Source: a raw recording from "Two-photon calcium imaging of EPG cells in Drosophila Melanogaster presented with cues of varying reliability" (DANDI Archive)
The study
The authors image EPG (head-direction, or compass) neurons in flies given direction cues of varying reliability (a bright stripe, wind, or both), to ask how cue reliability shapes the head-direction signal and how cues are combined and learned.

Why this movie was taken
One of many recordings; this one is the initial wind-only block, before stripe and wind were paired. A head-fixed adult female Drosophila (fly 32, 60D05/GCaMP7f) walks on a ball; in closed loop the wind moves with her turns. Two-photon imaging shows EPG neurons in the protocerebral bridge, which runs across the frame; each half maps the full circle of directions. GCaMP7f brightens with calcium. Top: fluorescence, mean of 12 planes. Bottom: rise above each pixel's 20th percentile in this clip; leftover brain movement also shows. 183 frames, 0 to 59.47 s, about 0.33 s apart (3 volumes averaged); motion-corrected in plane, smoothed, rotated 90 degrees; possibly mirrored; scale not recorded. The clip is the stretch with most turning of three random ones. Heading, sampled every 1.5 s, stays within about 80 degrees of its start; larger excursions: +53 (6 s), -73 (16.5 s), -76 (34.5 s), +55 (42 s), +67 (48 s).

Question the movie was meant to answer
With wind as the only direction cue, how is EPG activity distributed along the bridge over time, and does it relate to the fly's heading?

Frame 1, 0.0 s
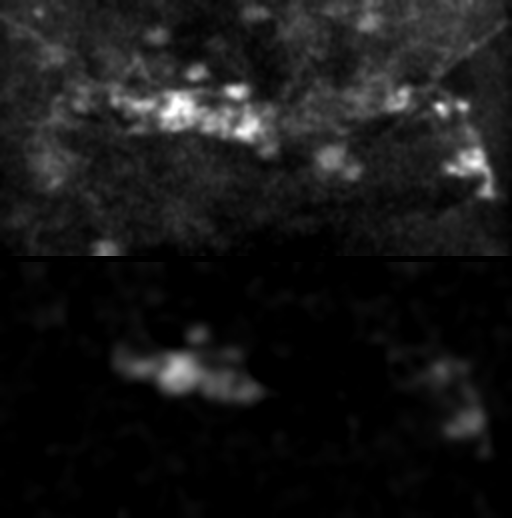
The EPG neurons are holding a compass signal: calcium is raised in one limited group of glomeruli in each half of the bridge, while the rest stays near baseline. Each EPG neuron has dendrites in one wedge of the ellipsoid body and sends an axon to one bridge glomerulus, so a single activity bump on the ring appears here as two, one per half. Known work attributes the bump to recurrent excitation and broad inhibition, partly through Delta7 neurons in the bridge. P-EN neurons push it around as the fly turns, and ring neurons anchor it to cues. Wind deflects the antennae and reaches the compass through R1 ring neurons. With wind alone, the experiment asks whether that input keeps the bump tied to heading.

Now one half is active from its middle toward the midline, peaking mid-half, and the other at its lateral, down-curving end. The medial part of that second half is quiet, as expected if the halves carry matching copies. The first bump is stronger and broad. The small round spots beside the bridge are probably EPG cell bodies; one has also risen in calcium. A single frame cannot show whether this position reflects heading.

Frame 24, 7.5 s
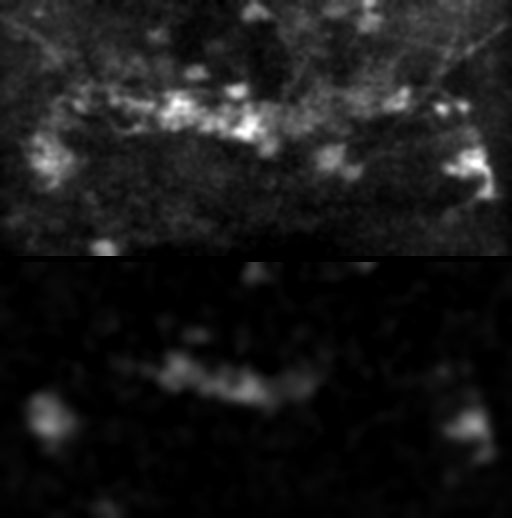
The EPG bump wavers around one place for about six seconds, then shifts forward between 6.2 and 7.5 s. One brief excursion comes early: at 0.7 s the first half's middle glomeruli empty while calcium gathers at the midline and at that half's lateral end, and by 1.3 s the bump is back. In the later shift, calcium falls in the mid-half glomeruli and the peak moves toward the midline, while this half's lateral end becomes strongly active. In the other half, the lateral tip stays active, its neighbouring outer part dims, and weak activity appears just past the midline. Both copies thus move the same way along the bridge and wrap around, as expected for one bump rotating on a ring.

Heading climbs to +53 degrees at 6 s, just as the bump sits furthest backward, and falls to +7 by 7.5 s as the bump moves forward. P-EN input from that return turn is therefore the likely driver. The bump travels roughly 75 degrees against 46 degrees of listed turning, so it overshoots or slips as well. The 0.7 s excursion falls between heading samples, so a quick turn or a network fluctuation could explain it.

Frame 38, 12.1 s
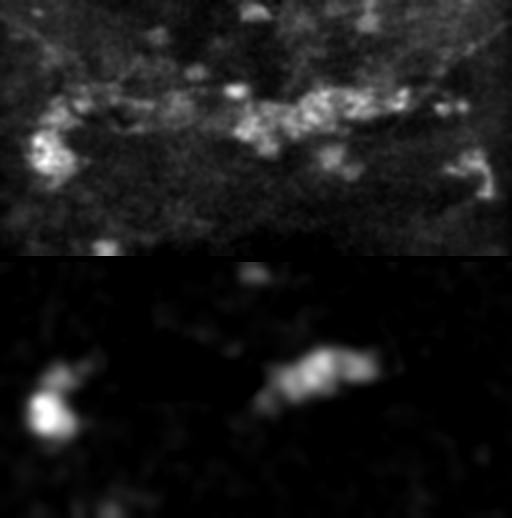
The EPG bump keeps rotating in the direction it began, but in steps with brief slips back. Activity leaves the first half's mid and then medial glomeruli, crosses the midline and settles in the medial to middle part of the second half. Meanwhile the second half's lateral end falls quiet, and the first half's lateral end strengthens and spreads inward, as one bump wrapping around two matching maps should. At 9.1 and 11.4 s the vacated medial glomeruli and the opposite lateral end partly regain calcium together, so these slips are probably real network movements rather than brain motion.

By 12.1 s the bump is brighter and more compact, with its former positions silent, consistent with recurrent excitation winning against broad inhibition. In other recordings the EPG bump grows with turning speed (PMC5440168), so brightness alone does not show better wind anchoring.

Two processes seem to be at work. By 10.5 s the bump lies roughly 120 degrees forward of its early position, yet the listed heading only moves between +5 and +14 degrees, so the offset between bump and heading has probably slipped. The last step differs: heading swings from +14 to -28 degrees between 10.5 and 12 s, and the final advance of about 40 degrees fits P-EN input from that turn.

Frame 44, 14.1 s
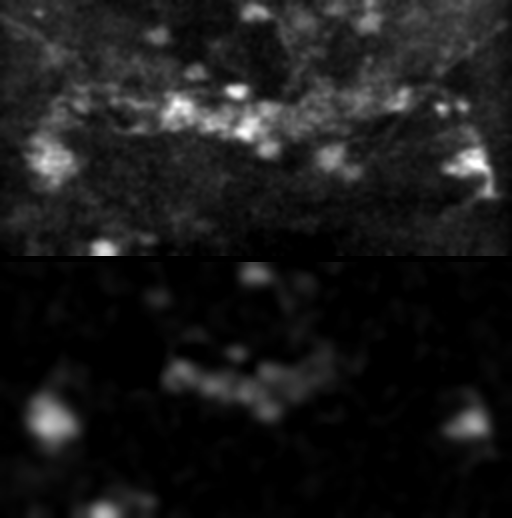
The compass bump reverses, rotating back toward the position it held near 7.5 s. From 12.7 s EPG calcium falls in the middle of the second half of the bridge, while that half's lateral end and the medial glomeruli gain it. Two round spots flanking the bridge at the midline brighten too, peaking about a second after the second half's inner glomeruli; they are probably EPG cell bodies, whose calcium follows more slowly. The first half's lateral end fades last, losing its inward spread first. Then, between 13.7 and 14.1 s, activity jumps into the first half's medial and inner-middle glomeruli. The sites change as expected for one bump moving backward on the ring, and this is larger than the earlier slips.

The bump also becomes weaker and broader. GCaMP decay in EPG neurons just left, while their neighbours are recruited, probably explains part of this, as may the averaging of three volumes during a fast shift.

Heading turns back from -28 degrees at 12 s to +6 at 13.5 s, so P-EN input from that turn is the likely driver. The bump has moved roughly 75 degrees by 14.1 s, about twice the listed turn, so either the fly kept turning after 13.5 s or the bump slipped further.

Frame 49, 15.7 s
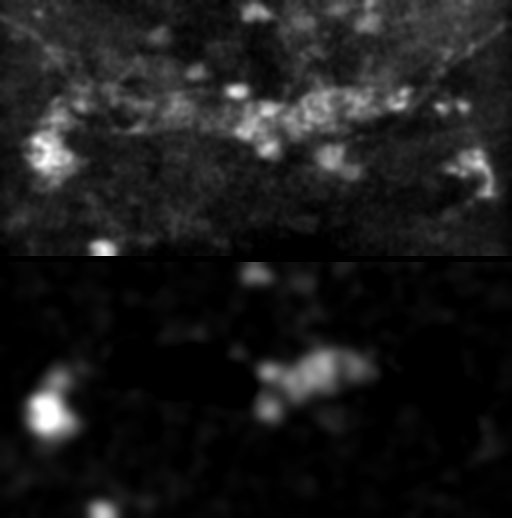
The EPG bump's reversal is short-lived: it peaks around 14.4 s, then the bump rotates forward again, back to about where it was at 12.1 s. Calcium first rises a little more in the first half's inner-middle glomeruli, then collapses there between 14.7 and 15.0 s as activity crosses the midline into the second half's medial to middle glomeruli. The first half's lateral end strengthens and spreads inward, while the second half's lateral end fades over about a second. Both copies thus turn around together, so this was a rotation of one bump, not a local fluctuation.

The bump brightens and sharpens as it settles, suggesting that recurrent excitation and inhibition are consolidating it; stronger turning-related input could also contribute. A spot above the medial first half dims as that region empties, as expected for the soma of an EPG neuron projecting there.

Heading falls from +6 degrees at 13.5 s to -13 at 15 s, so P-EN input from a turn in this direction fits the forward shift. This is the third reversal in a row whose direction matches the listed turn, but self-motion integration could produce that without wind.

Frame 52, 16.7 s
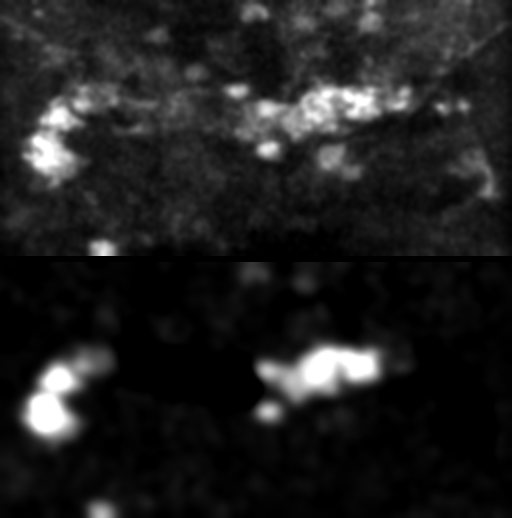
The compass bump strengthens and creeps further forward, without another jump. From 15.7 to 16.7 s, EPG calcium climbs steadily in the second half's inner-middle to middle glomeruli. In the first half, activity spreads inward from the lateral end, first to the next glomeruli and then weakly beyond. The residual signal at the second half's lateral end fades. Both copies thus gain mainly on their leading side. Two round midline spots, probably EPG cell bodies, brighten along with them.

Continued turning input through P-EN neurons could explain both the growth and the advance. Recurrent excitation as the bump settles, and GCaMP's slow rise after the recent shift, probably add to it.

Heading swings from -13 degrees at 15 s to -73 at 16.5 s, and over those moments the bump advances by about 60 degrees, so it follows this turn with a gain near one. Yet it now lies roughly half a map from its start, judged without marked glomerulus borders, which is about twice the net turn. The extra displacement built up before 10.5 s, when the bump advanced without a matching listed turn, so the bump's offset from heading has probably slipped.

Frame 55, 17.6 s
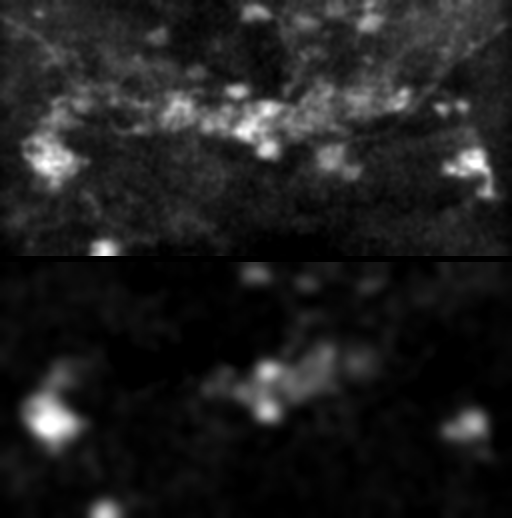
The compass bump reverses again, rotating back toward the positions it occupied at 14.4 s and earlier. EPG calcium falls first on the old leading side by 17.0 s: the second half's middle glomeruli dim, and the first half loses its inward spread. By 17.6 s the second half's medial to middle glomeruli have largely collapsed, the first half's activity has shrunk to its lateral end, and the second half's lateral end has switched on. Glomeruli of the inner first half also brighten in raw fluorescence, though little in the rise panel, probably because their baseline in this clip is high. Both copies therefore turn back together. Two round spots at the midline, probably EPG cell bodies, reach their peak only at 17.0 s and then dim more slowly than the glomeruli.

The bump is weaker and split across old and new sites, probably because GCaMP decay overlaps new recruitment.

Heading was -73 degrees at 16.5 s, and the bump has moved back about 50 degrees since 16.7 s, so P-EN input from a return turn could drive this. That timing favours turn-following over pure drift, even if the bump's offset from heading has slipped.

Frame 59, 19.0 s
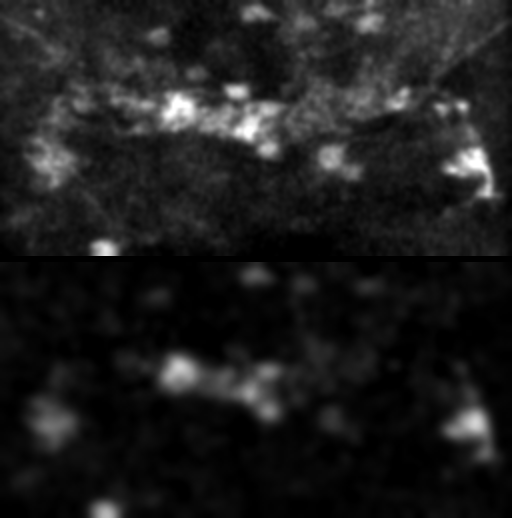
The compass bump continues its backward rotation and comes within about 30 degrees of the place it held in the first seconds. It pauses first: until 18.3 s EPG calcium persists in the second half's medial glomeruli and in two round midline spots, probably cell bodies, while the first half's lateral end fades only a little. Between 18.3 and 18.6 s the glomeruli at both of these sites drop sharply, and the first half's mid-half glomeruli, just starting to rise at 18.3 s, take over as the peak. The second half's lateral end strengthens and extends to its tip, so both copies move together again.

Heading returns from -73 degrees at 16.5 s to +6 at 18 s, so P-EN input from that turn probably drove the first part of the rotation. But at 18 s the bump still lay roughly 90 degrees forward of where it sat at similar headings in the first seconds, so the offset slip that began near 8 s was still present. The jump after 18.3 s comes after that turn. It could be lagging integration, a turn missed between samples, or the offset sliding back. The dim signal left at the first half's lateral end may be GCaMP decay or a broad bump.

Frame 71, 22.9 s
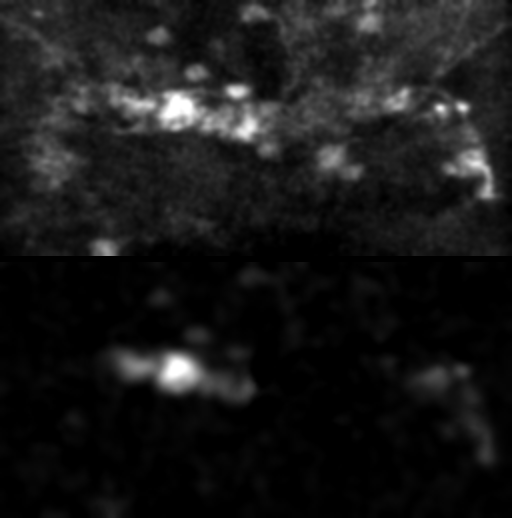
The compass bump rotates further backward, but with forward slips on the way. By 19.6 s EPG calcium has left the first half's mid-half glomeruli, while that half's lateral end and the glomeruli around the midline gain it. By 20.3 s this is undone, and the first half's lateral end fades. A smaller slip at 22.2 s dims the mid-half peak and revives the second half's lateral end. By 22.9 s the first half's peak is bright and extends outward; in the second half, activity has moved inward from a weakening lateral end. The matching shifts support rotation of one bump.

A spot below the first half's lateral end dims more slowly than those glomeruli, as slower calcium clearance in an EPG soma would predict.

Heading goes from +3 degrees at 19.5 s to +29 at 21 s and +12 at 22.5 s. The backward move to 21.2 s and the slip at 22.2 s fit P-EN input from those turns in direction. Their sizes do not: the bump moves about 100 degrees backward against 26 degrees of listed turning, and ends roughly one glomerulus past its early position at a similar heading. The offset has therefore swung from ahead of its early value to behind it. Small unsampled turns, or drift under a weak wind cue, could cause this.

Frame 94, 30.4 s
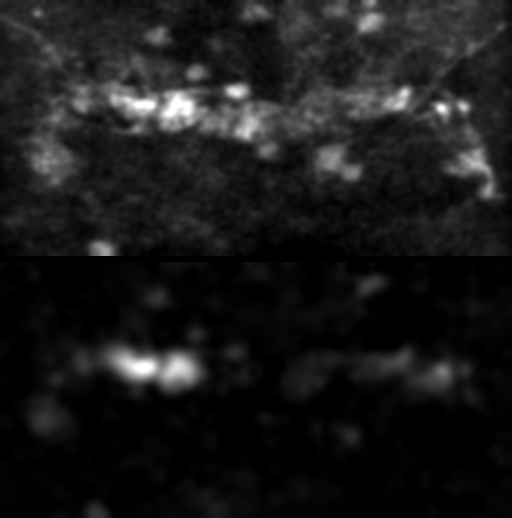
The compass bump stays mainly in the first half's middle and outer-middle glomeruli but loses its form three times. EPG calcium drops and broadens at 24.2, 26.8 and, most severely, 28.8 s. Each time calcium first spreads into the medial first half and the second half's lateral end, a matching forward slip. At 28.8 s activity is spread weakly over almost the whole bridge, with only the second half's lateral end strong, so for a moment there is hardly one bump. It re-forms within about a second each time at nearly the same site, as recurrent excitation with broad inhibition would do.

The slips follow turns: heading dips to -21 degrees at 24 s and -9 at 28.5 s and is down to +6 at 27 s, while the bump swings backward again as heading rises to +24 at 25.5 s and +27 at 30 s. P-EN input is the likely driver, and fast swings averaged over three volumes may add to the blur.

By 30.4 s the first half's peak favours its outer-middle glomeruli, its medial part falls quiet, and the second half's activity leaves the lateral tip and extends inward. The bump now lies about two glomeruli backward of its early position, although headings are similar, so the offset has slipped further. Anchoring to wind should have prevented this if it were strong.

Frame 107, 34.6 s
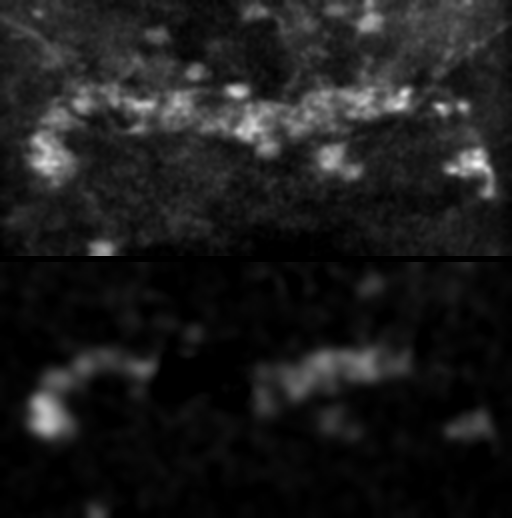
The compass bump holds for about three seconds, then rotates forward quickly. Until 33.3 s, EPG calcium stays in the first half's middle and outer-middle glomeruli, with the peak edging from the outer to the inner of these as heading falls from +26 degrees at 31.5 s to +9 at 33 s. At 34.0 s activity spreads medially. At 34.3 s weak calcium lies across the medial glomeruli and midline with both lateral ends rising, and by 34.6 s the mid-half has emptied, while the first half's lateral end and the second half's medial to middle glomeruli take over. Both copies therefore move together, and the intermediate sites show that the bump went forward round the ring.

The bump is dimmer and spread out, probably because new recruitment overlaps GCaMP decay, as the leftover signal at the second half's lateral end, which it probably swept past, suggests.

Heading reaches -76 degrees at 34.5 s, so P-EN input from a turn is the likely driver. The bump is again near where it lay at -73 degrees, but this is not evidence for a fixed offset. It has moved about 250 degrees, two thirds of the map, for a listed turn of 85 degrees, so it overshot from a displaced starting place. A wind signal pulling the bump back could do that, as could an error in self-motion integration or a larger turn between samples.

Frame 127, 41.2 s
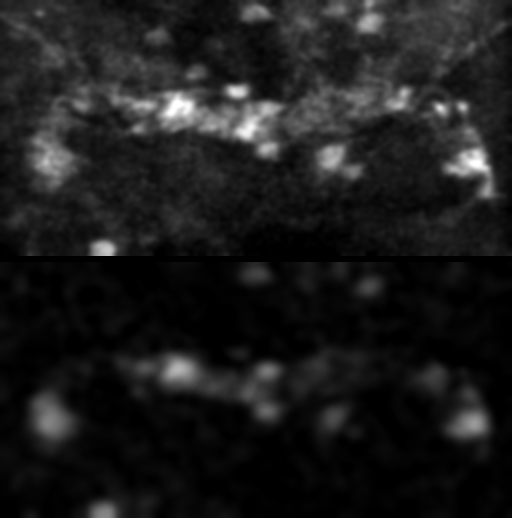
The compass bump stays near the excursion position for about six seconds although the fly has already turned back, so bump and heading are clearly out of step. Heading returns from -76 degrees at 34.5 s to +9 at 36 s and then stays between +1 and +16 until 40.5 s, yet EPG calcium remains centred on the first half's lateral end and the second half's medial to middle glomeruli. The bump takes only part of the return: it sharpens at 35.0 to 35.6 s and edges back by about 35 degrees, as the second half's lateral end, nearly silent at 35.0 s, is recruited again. By 37.3 s it has slid forward once more and broadened, with weak activity reaching the first half's mid-half.

By 38.9 s the second half's peak moves toward the midline and dims, its lateral end revives, and the first half loses its inward spread, so both copies edge backward. A small forward slip at 40.2 s partly undoes this. From 40.8 to 41.2 s activity appears in the first half's middle glomeruli and strengthens at the second half's lateral end, while the first half's lateral end stays active, so old and new positions share the signal.

Recurrent excitation can hold a bump in place, and a turn too fast or too brief for P-EN input to integrate fully would leave it displaced. If wind input was correcting the error, it took several seconds.

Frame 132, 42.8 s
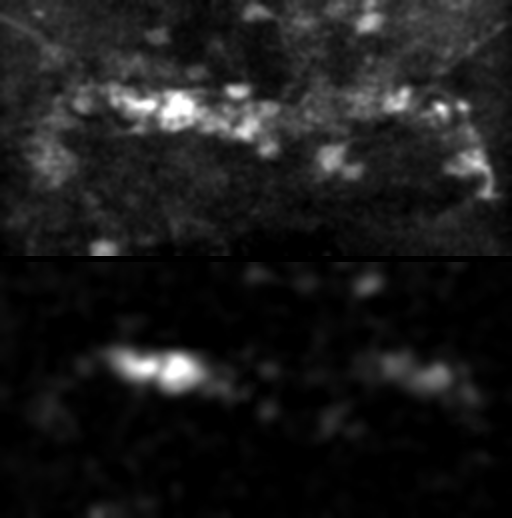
The compass bump changes over to a backward position and re-forms as a compact peak. The move first falters: at 41.5 s EPG calcium drops in the first half's inner-middle glomeruli while its lateral end holds, and weak activity is spread over most of the bridge. By 41.8 s the lateral end collapses and the middle and outer-middle glomeruli brighten strongly, while the second half's activity moves inward from its lateral end. For about a second, then, the old and new positions were active together and the change looks more like a handover than a smooth rotation. A small forward slip follows at 42.2 to 42.5 s, with both lateral ends partly recovering, and is undone by 42.8 s.

Silence at the former sites and a brighter peak fit recurrent excitation winning against inhibition, perhaps with added turning drive. A soma below the first half's lateral end fades late, as slower calcium clearance would predict.

Heading rises from +13 degrees at 40.5 s to +55 at 42 s, so P-EN input from that turn fits the direction. But the bump shifts by about 200 degrees against 42, so this also removes most of the forward displacement it had kept since 34.6 s. It lands one glomerulus or more backward of its place at +53 degrees near 6 s, so the offset is not fixed.

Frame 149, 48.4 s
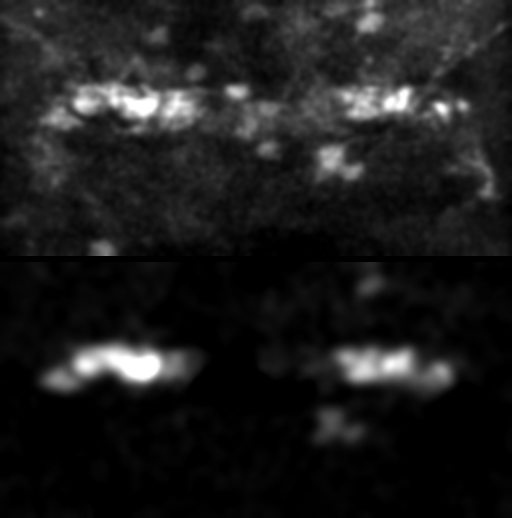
The compass bump swings forward several times, each time returning, then rotates backward past its position at 42.8 s and strengthens. At 43.5, 44.4 to 44.8 and 45.7 s EPG calcium spreads into the first half's medial glomeruli while the second half's lateral tip gains it. At 43.8 and 45.1 s the middle and outer-middle glomeruli are back as the peak. By 46.4 s the peak has moved outward, and the second half's activity has shifted inward from its lateral end. After little change to 47.4 s, both copies step backward by 48.4 s: the first half lights up from middle to outer glomeruli, and the second half's middle glomeruli brighten strongly.

Heading climbs steadily from +14 degrees at 43.5 s to +30 at 46.5 s and +67 at 48 s, so P-EN input fits the overall backward rotation, and the last 37 degrees of turning match a bump step of about 35 to 40 degrees. Turning drive may also strengthen the bump. The swings of 50 to 80 degrees before 46 s have no counterpart in the listed headings, so small unsampled turns or network fluctuations must cause them.

Since the +55 degree heading at 42 s the bump has shifted about a glomerulus, roughly 50 degrees, for a net turn of 12 degrees, so the offset keeps slipping even while single turns are followed well.

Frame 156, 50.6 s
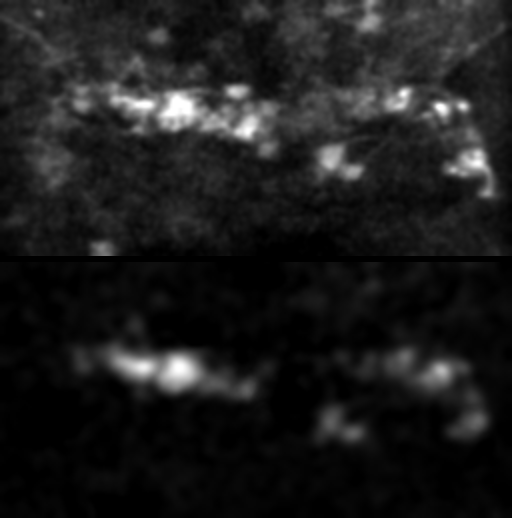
The compass bump reaches its backward limit and then rotates forward, as a return turn from the +67 degree excursion would predict. It holds until 49.0 s while EPG calcium strengthens in the second half's middle glomeruli. By 49.7 s the first half's outer glomeruli have dimmed and its inner-middle ones have brightened; in the second half the middle glomeruli fade, leaving the outer ones relatively stronger. After little change to 50.3 s, activity extends into the first half's medial glomeruli just as the second half's lateral, down-curving end switches on. These matched sites fit one bump rotating.

P-EN input probably drives both steps. The bump is weaker and broader by 50.6 s, probably because the new sites are recruited while GCaMP decays at the old ones; weaker competition or reduced turning drive could add to this. Two somata below the second half brighten with its middle glomeruli and stay visible after these dim.

The bump's limit at 48.7 to 49.0 s comes shortly after the heading sample at 48 s, and heading falls to +24 degrees by 49.5 s while the bump moves forward by about 30 degrees. Direction and timing therefore fit turn-following with some lag, but the bump stays well backward of its early position at comparable headings, so this turn does not correct the offset.

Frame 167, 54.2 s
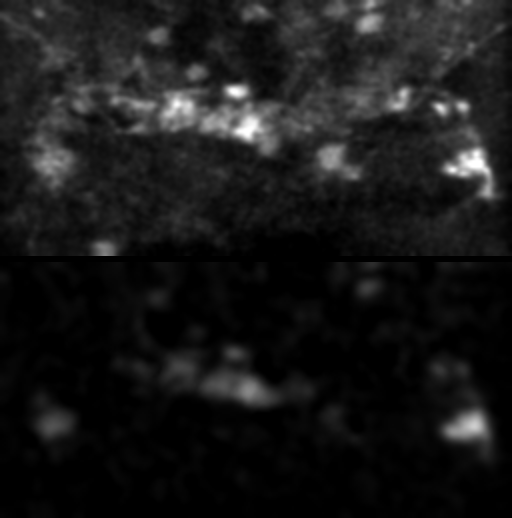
The compass bump moves forward overall but keeps slipping back, so the network is alternating between two neighbouring positions. At 51.3 s EPG calcium re-concentrates in the first half's middle to outer-middle glomeruli as the second half's lateral end fades. From 52.0 to 52.9 s the bump weakens and creeps forward: the first half's medial glomeruli and the second half's lateral end gain calcium, and the first half's lateral end appears faintly. By 53.6 s this is undone, with a bright mid-half peak and quiet lateral ends; by 54.2 s that peak collapses, and medial glomeruli and both lateral ends take over.

The matched changes argue for rotation of one bump. Small turns through P-EN neurons, or fluctuations under a weak wind cue, could drive them. The forward state looks weaker partly because medial glomeruli have a high baseline.

Listed headings change little, at +6, +2 and +13 degrees, while the bump moves forward by about 100 degrees. This is therefore mainly a slip of the offset. It brings the bump back close to its place in the first seconds at similar headings, as a slow pull by the wind cue would do, though a chance slip would look the same.

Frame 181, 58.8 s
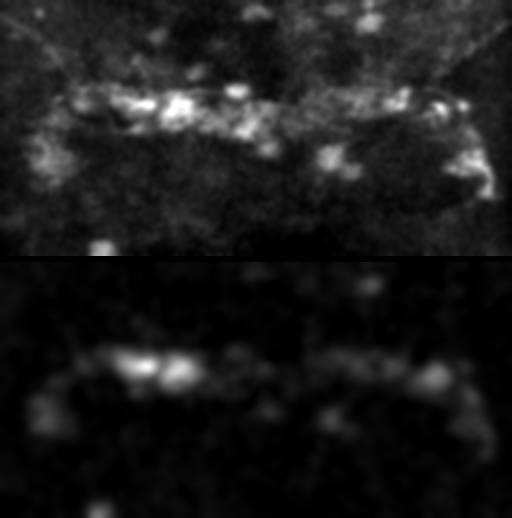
The compass bump keeps alternating between two neighbouring positions, then rotates backward past both. At 54.9, 56.5 and 58.2 s, EPG calcium peaks in the first half's mid-half glomeruli, while the second half's outer glomeruli gain it. At 55.9 and 57.2 s the mid-half dims, and medial glomeruli and both lateral ends carry more of the signal, with the 57.2 s swing reaching furthest forward. By 58.8 s the first half's outer-middle glomeruli join the peak, its medial part quiets, and the second half's activity leaves the lateral end and extends weakly inward.

The matched shifts favour rotation of one bump over brain motion. The larger movements match listed turns: heading is lowest, -2 degrees, at 57 s, when the bump is furthest forward, and +43 at 58.5 s, as it goes backward. P-EN input could drive these. The shorter swings have no counterpart at one heading sample per 1.5 s and may be quick turns or fluctuations under weak wind input.

The last rotation again exceeds the turn, roughly 140 degrees of bump against 45 of heading, and leaves the bump about two glomeruli backward of its early place. Until 57 s its offset from heading had been close to the early one. Across the clip the bump follows turns in direction, but its offset keeps slipping, and this cannot separate weak wind anchoring from imperfect self-motion integration.

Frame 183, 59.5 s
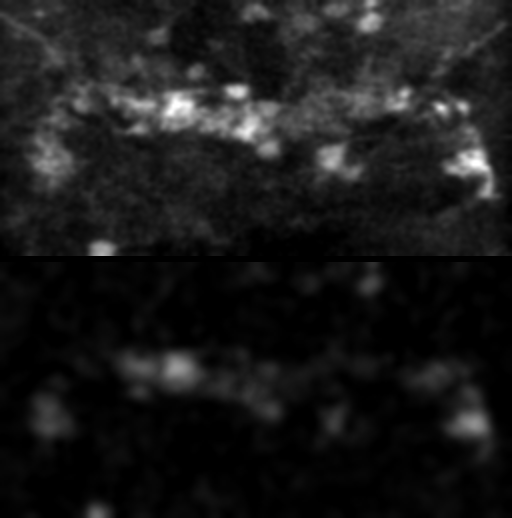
The compass bump rotates forward again, so 58.8 s was the backward limit of another swing and not a settled end position. By 59.1 s EPG calcium has dropped in the first half's outer-middle glomeruli while the mid-half peak largely holds. At the same time the second half's signal starts moving from its outer glomeruli into the lateral, down-curving end. By 59.5 s that end is the second half's peak, the first half's mid-half has dimmed too, and its medial glomeruli gain a little. Both copies shift together, as rotation of one bump predicts.

The bump is also much weaker and broader, probably because GCaMP decays at the old sites faster than the new ones fill, or because turning drive has fallen. A return turn from the +43 degree heading at 58.5 s, acting through P-EN neurons, would move the bump this way, but no later heading is listed, so a network fluctuation is equally possible.

The clip thus ends with a bump close to its early position but still wavering. With wind alone the network usually keeps a single compass bump, but its anchoring to wind remains unproven.

